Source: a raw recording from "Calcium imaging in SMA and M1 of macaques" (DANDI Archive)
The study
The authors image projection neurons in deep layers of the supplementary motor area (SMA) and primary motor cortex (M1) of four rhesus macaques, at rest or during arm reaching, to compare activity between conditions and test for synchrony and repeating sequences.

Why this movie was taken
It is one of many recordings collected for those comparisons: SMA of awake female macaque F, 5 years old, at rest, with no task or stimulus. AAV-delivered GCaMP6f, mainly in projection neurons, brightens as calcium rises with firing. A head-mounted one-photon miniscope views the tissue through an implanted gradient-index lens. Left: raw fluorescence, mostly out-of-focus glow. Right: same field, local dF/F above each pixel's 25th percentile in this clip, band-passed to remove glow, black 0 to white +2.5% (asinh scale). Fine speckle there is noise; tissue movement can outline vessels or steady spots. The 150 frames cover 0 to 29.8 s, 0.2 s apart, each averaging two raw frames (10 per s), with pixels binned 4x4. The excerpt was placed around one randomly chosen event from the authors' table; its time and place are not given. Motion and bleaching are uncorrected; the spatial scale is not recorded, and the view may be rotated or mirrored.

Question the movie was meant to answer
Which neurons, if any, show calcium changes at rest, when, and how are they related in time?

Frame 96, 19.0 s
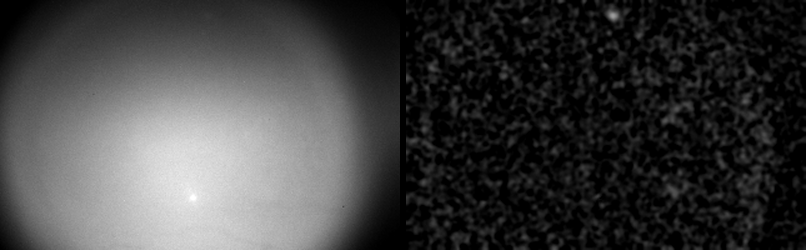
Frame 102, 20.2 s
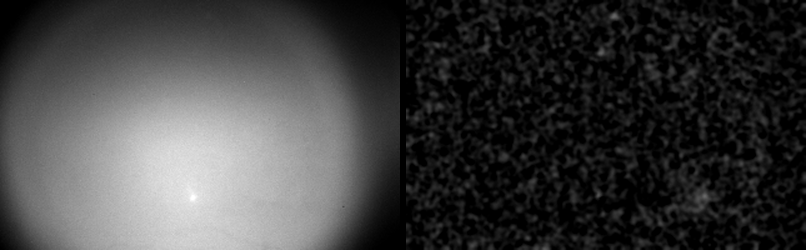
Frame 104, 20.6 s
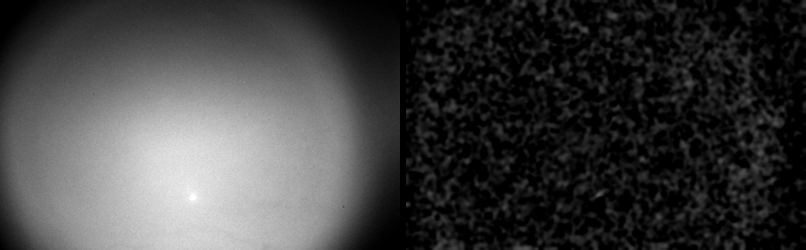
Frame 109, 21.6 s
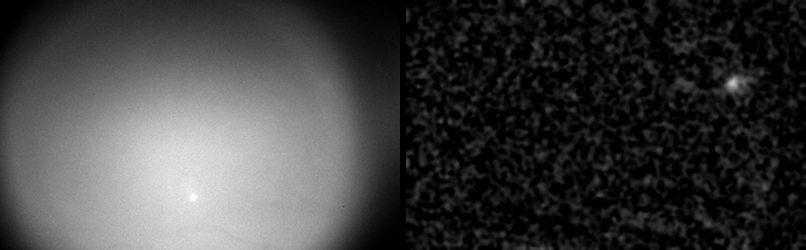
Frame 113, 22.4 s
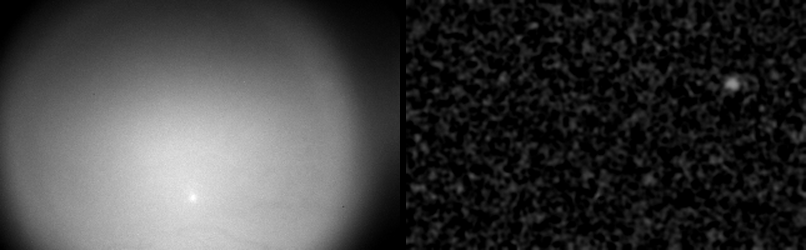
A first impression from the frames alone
Two brief field-wide rises in glow about 1 to 1.5 s apart, with almost no tissue shift. Seen: the rim band appears at 19.0 to 19.6 s, is nearly gone by 20.2 s and returns at 20.4 to 20.6 s. The notes put the raw glow change at 1 to 2% over the tissue, while the bright raw spot hardly moves. No resolved cell is bright enough to account for it. Established: one-photon glow sums many defocused somata and processes, so a shared rise can report population activity that single-cell traces miss. Inference: a uniform percentage change in excitation should give flat dF/F, which the band-pass would remove. A band that stops at the lens rim suggests tissue rose proportionally more than the dim margin. A camera offset in the margin could produce the same edge, so this does not exclude lamp changes. Blood volume and small axial movement also remain possible. This matters because the study tests for synchrony.

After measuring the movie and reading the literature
Monkey cortex glow flickers beyond the visible cells
In a resting monkey's supplementary motor cortex the whole blurred background brightened twice within about 1.5 seconds, by roughly 6% and 3%; such shared flickers occur in all five other recordings opened, and in this animal they do not look like a simple lamp change, but whether nerve cells, blood or small depth movements cause them was not tested.

The cause of these rises could not be tested: there is no calcium-independent channel, lamp log, accelerometer, video or unsaturated focus marker.

Both rises are real. Offset-corrected light dipped to -2% at 18.6 s, rose to +4% by 19.2 s, fell to about +1% at 20.2 s and reached +3.5% at 20.6 s. The rim band follows this glow (r=0.90). Sideways movement stayed under about 0.8 pixel. Two-frame averaging, binning, fixed contrast and excerpting could blur such changes but not create them, since the left panel is not filtered. Placing the excerpt around a cell event may favour active moments. The rim band's form does come from processing: a simulated uniform gain draws it too.

They are not unusual. This clip has seven glow peaks, and 5 of 5 other movies fluctuate, with one shared component carrying 66-98% of coarse variance over the six. A close pair appears in 0 of 2 other movies of this monkey.

To test the lamp I compared equally bright pixels around the lens. In monkey F, 3 of 3 movies show a two- to threefold difference in the dimmest band (here right 0.69, top 1.83, left 2.10), and each rise alone shows it. A partly dark frame from monkey Q gives 1.65, 1.64, 1.65. This counts against a uniform lamp or gain change in F. Two limits remain: F has no dimmed frame of its own, and stray light not driven by the lamp on the right would imitate the result. The pattern is the same in 5 of 5 glow events tested, which fits a fixed optical map as well as tissue. In Q, 0 of 3 movies show the large difference, and lamp change there is not excluded.

For neural activity: subsecond rise and ~0.6 s decay suit GCaMP6f (inference). Resolved cells began at higher glow in 3 of 6 movies, 1 of 6 after correction, and not in this clip (p 0.30). Against it: glow was raised at 6 of 6 movement excursions in F, significant in 2 of 3 movies, which also fits a movement artefact, and blood can shift fluorescence without calcium.

The source paper removes background and tests synchrony between cells; I found no report of the glow. Field-wide neuropil bursts are known in mouse striatum (PMC6338468), and large background fluctuations are standard in microendoscopy (PMC5871355). What is left as new is a description in macaque SMA, in one animal, without a proven cause.

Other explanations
(1) Small axial motion or pressure, about 22%. For: glow was above median at 6 of 6 excursions in F, significant by shift test in 2 of 3 movies (0.013, 0.027; this clip 0.26). Against: the largest glow event had least shift. Focus untested. (2) Haemodynamic absorption, about 20%: GFP moves ~1% in mouse cortex without calcium. Against: 6% within ~0.6 s is fast. Vessel contrast stayed 0.97-1.01, but its slope on glow was slightly negative (-0.26, CI -0.40 to -0.05), which offset error could produce. (3) LED, gain or camera change, about 13% in F. Checks count against it, but stray light that does not scale with the LED, or an uneven black level on the right, would imitate the result, and the fixed pattern across events fits that. In Q it is not excluded: glow matches the dimmed frame (ratio 0.31-0.32 from 953 to 2400 raw), with regional differences only to about 17%; these are outside the intervals, so not exact gain. (4) Display processing explains the band's form: a simulated uniform 5% gain through a stand-in band-pass also draws both rims, so the band alone does not show tissue rising more than margin, as the first reader allowed.

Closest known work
Nearest: PMC6338468 (opened, passages): microendoscopy of GCaMP6s in mouse striatal cholinergic neurons; neuropil rises synchronous across the field, attributed to collective spiking. Same: field-wide bursts through a GRIN lens. Differs: species, area, cell type, slower decay (annulus median 2.32 s), neuropil precedes somata, mechanism tested in slices. PMC5871355 (CNMF-E, opened): microendoscope background fluctuates on cell-like timescales with larger variance than cells, from out-of-focus neurons, neuropil, blood or z drift; the same phenomenon as a nuisance, in mouse. PMC12119086 (opened): blood-related changes in GFP. PMC7647397 (opened): widefield fluorescence simulated as coming from large tissue volumes. PMC8382832 (opened): macaque V1 microendoscopy; no background analysis in the passages found. PMC4956408 (opened): macaque V1 widefield GCaMP6f; only heartbeat-locked acquisition seen. Left as new: only its description in macaque SMA and its non-proportional spatial pattern in one animal.

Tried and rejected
Spot amplitude and width as focus test: spot saturated, 4-13 pixels at 255. Spot skirt as gain test: slopes 0.64, 12.6, 5.4, uninterpretable; the 0.64 here leans towards gain. Texture contrast falling with glow (about -0.3 in several movies): the dimmed frame gives -0.25 at the same assumed offset and one F movie gives 0, so dropped. One zero-change intensity (884-927 raw) as camera offset: regions disagree. Single margin strip: replaced by matched regions. Simulated gain through noiseless 8-bit display: absolute values spoiled by quantisation, but regions agree with each other. First motion script crashed, rerun as 13.

